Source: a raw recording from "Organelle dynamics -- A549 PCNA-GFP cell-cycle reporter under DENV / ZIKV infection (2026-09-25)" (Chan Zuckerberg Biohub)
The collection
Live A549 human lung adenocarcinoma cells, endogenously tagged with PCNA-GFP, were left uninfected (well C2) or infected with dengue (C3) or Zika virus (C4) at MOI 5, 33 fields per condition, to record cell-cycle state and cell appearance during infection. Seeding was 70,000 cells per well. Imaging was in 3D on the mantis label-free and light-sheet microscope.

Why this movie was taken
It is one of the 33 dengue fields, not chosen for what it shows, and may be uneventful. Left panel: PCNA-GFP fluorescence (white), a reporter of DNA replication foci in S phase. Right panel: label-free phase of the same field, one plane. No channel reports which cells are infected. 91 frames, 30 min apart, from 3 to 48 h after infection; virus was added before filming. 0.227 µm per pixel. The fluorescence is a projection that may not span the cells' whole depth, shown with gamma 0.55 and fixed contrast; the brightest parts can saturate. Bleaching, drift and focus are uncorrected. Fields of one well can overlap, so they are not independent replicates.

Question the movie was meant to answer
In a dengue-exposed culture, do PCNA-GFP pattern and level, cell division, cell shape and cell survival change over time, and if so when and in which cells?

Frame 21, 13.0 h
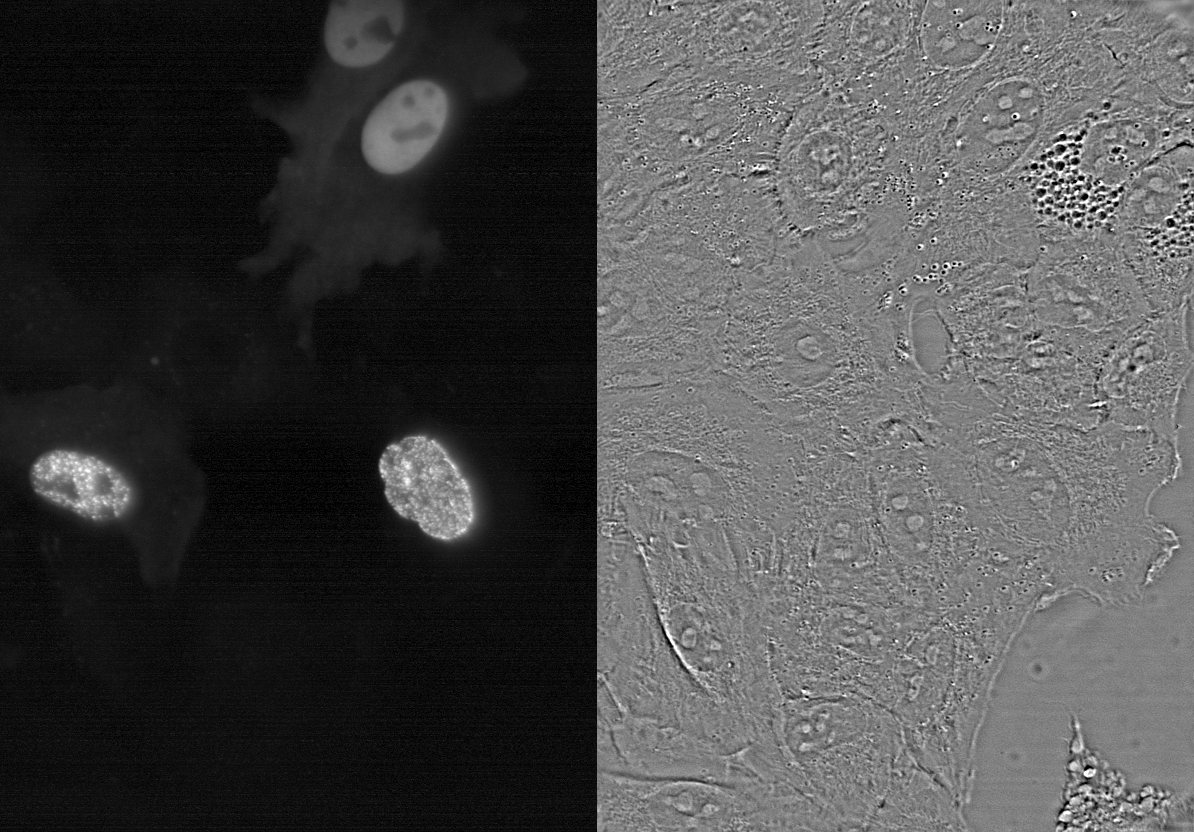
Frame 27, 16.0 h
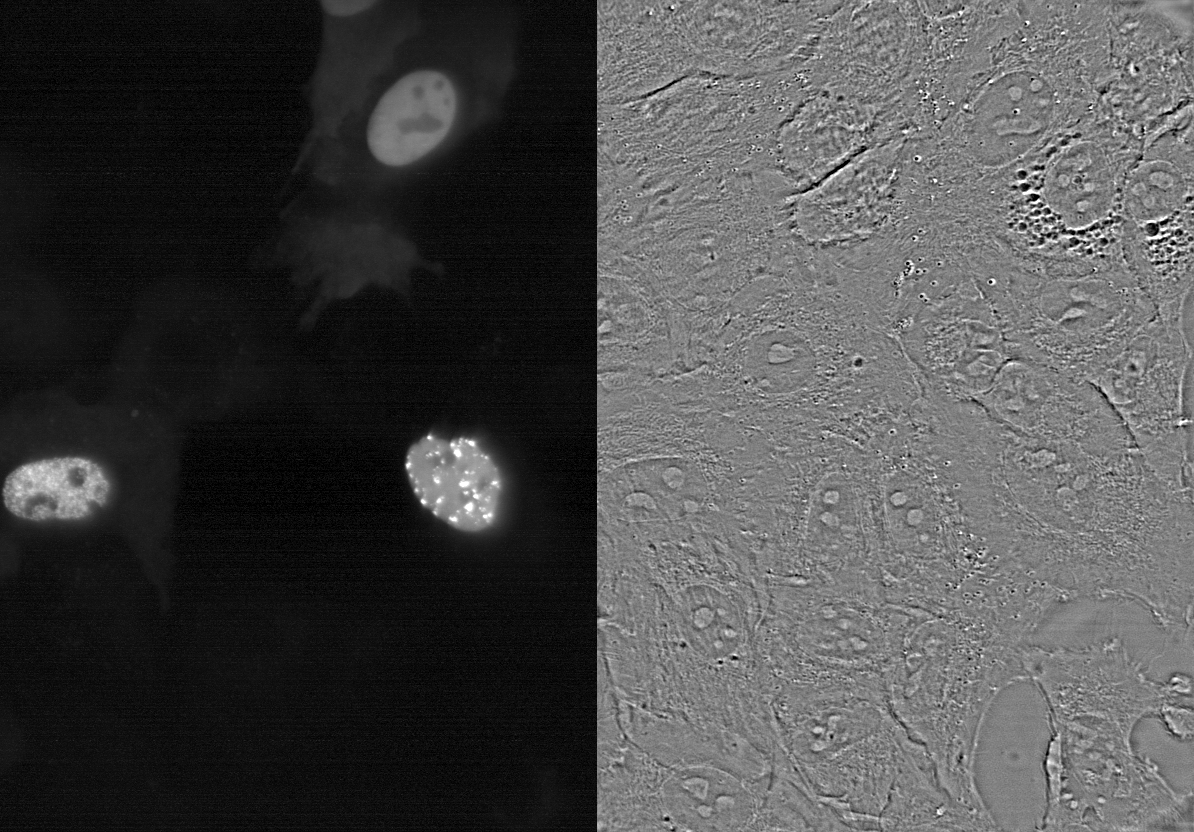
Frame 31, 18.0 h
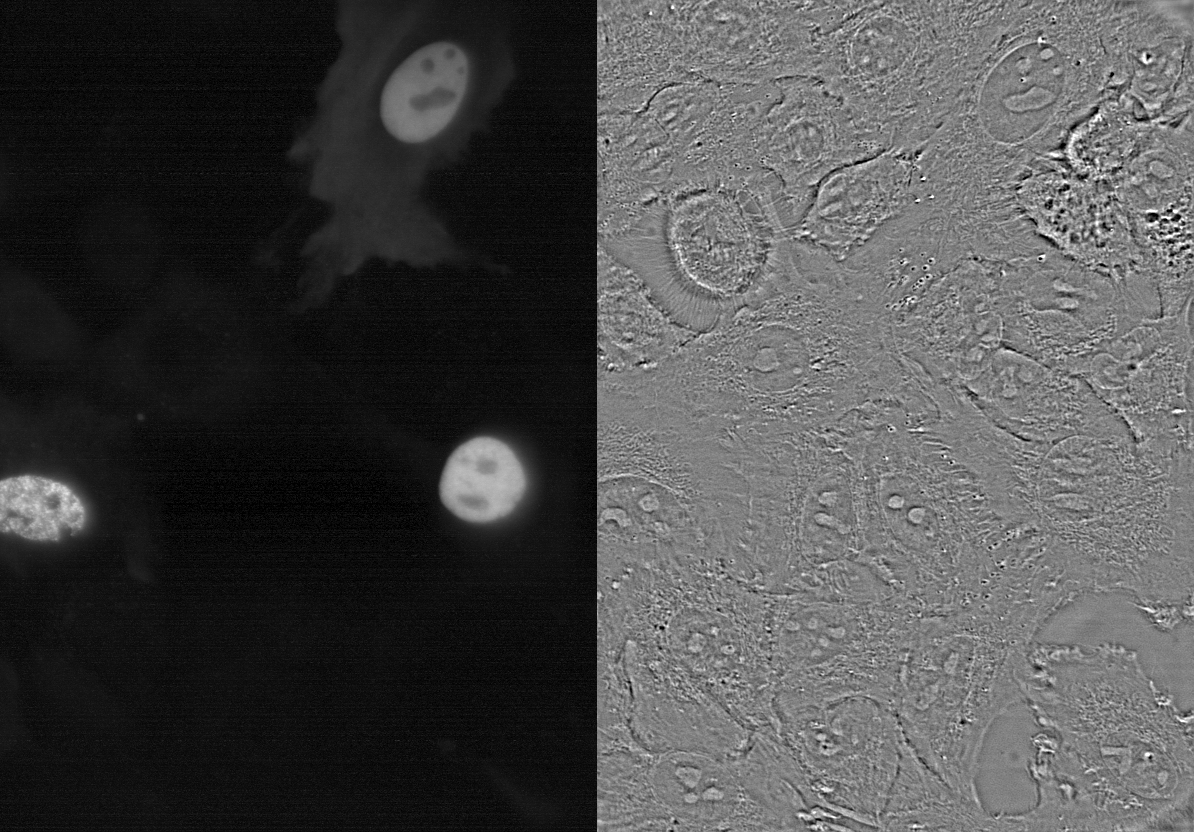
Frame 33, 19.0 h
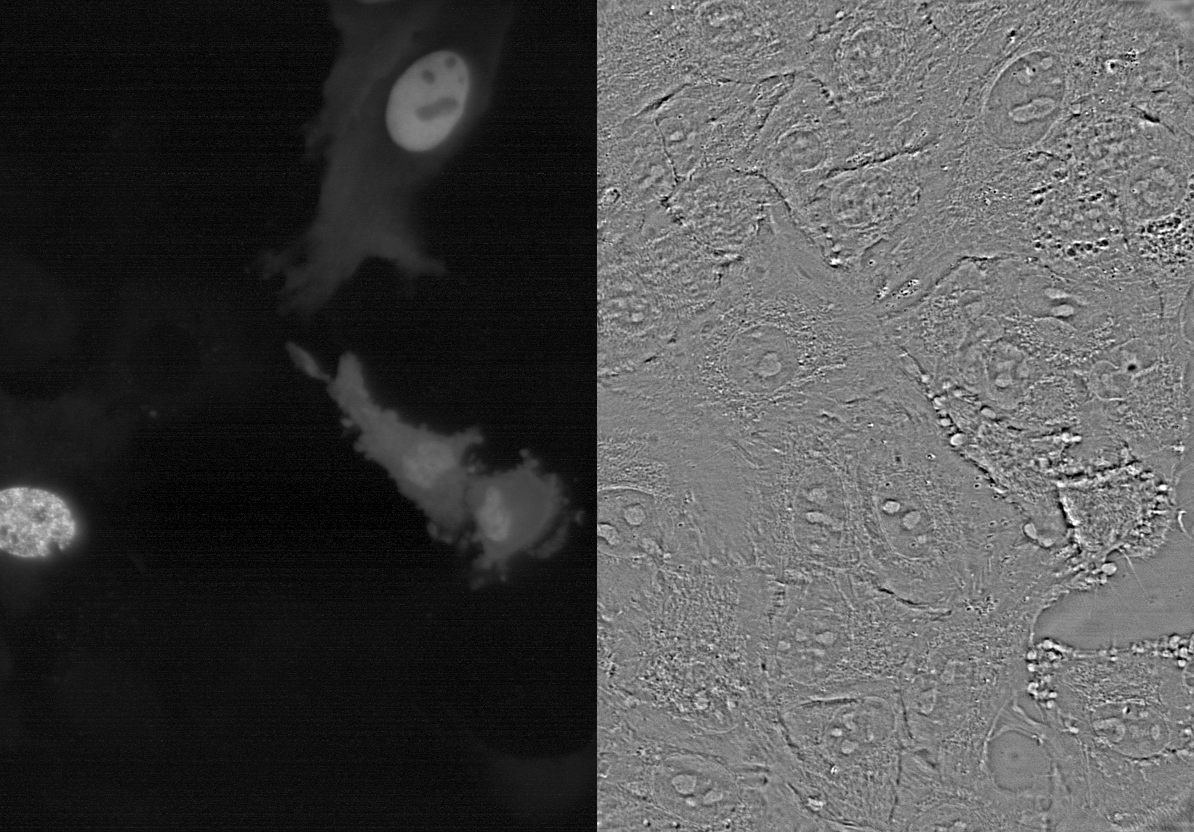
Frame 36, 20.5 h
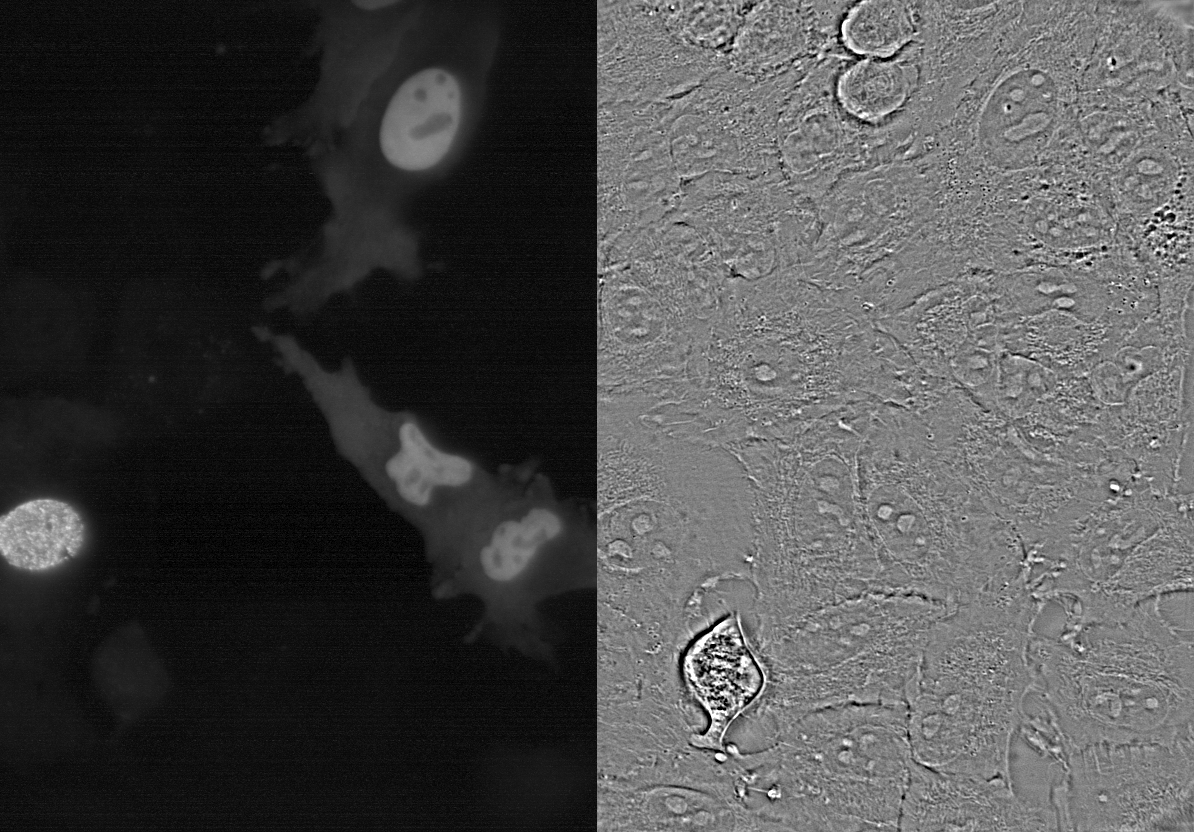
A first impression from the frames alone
A cell leaves S phase without a coarse late-focus stage, stays undivided for 18 h and dies from interphase. Seen: PCNA foci load at 13 h, persist as speckle with some brighter foci at 22 h, and are almost gone by 24 h. No stage of few large foci on a smooth pool appears, although the other S-phase cell in this field shows one at 15.5-16 h. A few small spots linger to about 28 h. The nucleus then stays smooth, appears larger by 38.5-40 h than before S phase, and fragments at 42 h with nucleoli intact until 41 h. The other S-phase cell divided about 2 h after losing its foci. Known: clamps are unloaded when forks finish, and some replication stresses also remove mid and late patterns. Inference: replication stopped before heterochromatin was copied, or it finished and the cell arrested in G2; death from that state is an unusual endpoint. Limits: 30 min sampling could miss a brief late stage, and part of the nucleus was out of view.

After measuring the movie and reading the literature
Dengue-exposed cells may stop copying DNA early
In one dengue-exposed culture of lung cells, 8 of 9 scored cells that stopped showing DNA-copying spots after about 18.5 hours did so without the normal coarse last stage and none of those 8 divided while filmed, whereas all 8 scored events in uninfected cells had that stage and were followed by division.

No channel here shows infection, DNA synthesis or DNA content, and each condition is one well. What follows is a pattern in PCNA-GFP-positive cells, not a mechanism.

A cell copying its genome shows PCNA in order: fine speckle, a rim around nucleus and nucleoli, then larger bright foci as compact chromatin is copied. The first reader saw a cell in a dengue field skip the last stage and never divide. The pixels confirm it. The left nucleus loads PCNA at 13 h, has a rimmed speckle at 21-23 h and is smooth at 24 h; its texture index stays at or below 0.18, while the dividing cell in the field reaches 0.345. Part of it was outside the field. In the cropping test six of seven coarse images stayed at or above 0.22; one fell to 0.17 on one side, so a stage under 30 min could have been missed.

Across fields, 8 of 9 dengue exits after about 18.5 h lacked the coarse stage (0.14-0.195), in all four dengue fields; 8 of 8 control exits (0.29-0.39) and 3 of 3 early dengue exits (0.28-0.345) had it. Events were chosen unblinded, 7 of 8 control exits come from one field, and two 0336 cells are sisters. None of the eight divided by death or 48 h; scored control exits were followed by division, about 2-4 h later where timed.

I favour copying cut short (about 65%). The best single case entered S at 23 h and faded over about 3 h from an early pattern. Other measurements weaken the case. Six of the eight left S 10-12 h after entering, so time since S entry fits as well as time since virus. One 0115 cell spent at least 15.5 h in S, inside the control range of 12.5-16.5 h. Nuclei grew as in controls before exit, and the main nucleus enlarged about 1.7-fold. Finished copying followed by G2 arrest remains possible. Three of the eight clearly die, so the main cell's death is not the rule.

The projection may miss depth, and size reduction, gamma and saturation alter foci, but these would have to spare 11 exits and affect eight in four fields. GFP-dim neighbours divide at 40-44.5 h, against a failing field but not excluding a well effect.

The nearest opened paper reports late translation arrest and eIF2alpha phosphorylation peaking at 24 h in DENV4-infected A549 cells; another reports DENV translation repression. A link to these nuclei is untested. The record reports no result. Searches found no live PCNA account in dengue, but one was refused. Decisive next: EdU and DNA content with NS3 stain, blinded scoring of all fields, a second well, and Zika.

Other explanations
1. S finished (coarse stage weak, brief or missed), then G2 arrest. For: nuclear growth like controls, 10-12 h in S, main cell had reached a mid-S rim pattern. Against: 8 of 9 late dengue exits lack the stage that 11 of 11 others show for 3-7 frames; the 0254 early-S cell. About 20%.
2. Replication stress or damage (nucleotide shortage, checkpoint, p53/p21). Rapid PCNA removal follows hydroxyurea (PMC11765805). A route to an early stop, not an alternative to it; untested, about 30% as mechanism.
3. Condition of this one dengue well (medium, density, light). Against: GFP-dim cells in the main field divide at 40-44.5 h (phase), and control cells go on through S. Not excluded with one well per condition. About 12%.
4. Optical or display artefact. About 3%. The fluorescence is a projection that may not span the nucleus, reduced in size, gamma-encoded and contrast-limited: foci outside the projected depth could be lost. This would have to hit 8 nuclei in four fields and spare 11 others; nucleolar edges stay sharp at foci loss. Saturation lowers the index of coarse nuclei, so it works against the difference. Control nuclei show coarse foci at 37-42 h, against bleaching or late focus loss.
5. Early dying state. Against: outlines and nucleoli stay intact for many hours and most of the 8 are still present near 48 h.
Unexplained: GFP-dim cells still divide; they may be uninfected, resistant or another subpopulation.

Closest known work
Nearest opened: PMC10653888 (passages): DENV4/ZIKV in A549; eIF2alpha phosphorylation peaks at 24 h, translation arrest with DENV4 but not ZIKV. Same cell line and similar timing; no DNA replication result in the passages read. Left as new here: a live PCNA time course showing S exit without the coarse stage, and no division, in a dengue-exposed well.
PMC5225315 (passages): DENV represses host translation in Huh7 and A549; no DNA replication result in the passages read.
PMC11765805 (passages): live rapid PCNA removal from forks after hydroxyurea. Same readout; drug, not virus, and reversible.
PMC9093132 (passages): ZIKV causes DNA damage and unscheduled mitotic entry in neural progenitors. Related virus, opposite outcome.
Not opened, abstracts only: PMC5133962 (ZIKV, p53 activation and arrest); PMC9937006 (coronavirus IBV polymerase, pol delta, S-phase arrest); PMC9235186 (duck hepatitis A virus, S-phase accumulation).

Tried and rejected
Coarse stage hidden by the field edge: tested by cropping; 6 of 7 images stay at or above 0.22, one side of the seventh falls to 0.17, so a very brief or one-sided stage is not excluded. A single odd cell: rejected, it repeats in three other dengue fields. One shared clock time: not supported; 0336 is tight (22.5-24 h) but its cells entered S within about 2 h of each other and two are sisters, and exits elsewhere run from about 19 h to 30 h. Early coarse-stage exits always dividing in dengue: not so; 2 of 3 divided, and the third (0254) had an index that dipped and recovered at 12-12.5 h and died by about 18 h undivided. Exception to the late group: 0254 edge cell, index to 0.226 with 3 frames above 0.22, coarse-like foci dissolving as it died. Death as the regular endpoint: 3 of the 8 clearly die (main 42 h, one 0336 cell about 45.5 h, one 0115 cell by 37.5 h); five remain at or near 48 h, one or two of them shrinking or deforming. Permanent absence of spots: the cut 0336 edge nucleus shows spots again at about 46.5 h; not explained. Growth after foci loss as a rule: rejected, most 0336 and 0115 nuclei stay flat; one 0336 track has a jump to 9663 px caused by a touching neighbour or merged mask, judged from the image. First Otsu area of the main nucleus at 40 h failed and was redone. A search for dengue and host DNA synthesis was refused, so the negative literature result is weak. No test of significance is given because cells, fields and sisters are not independent.

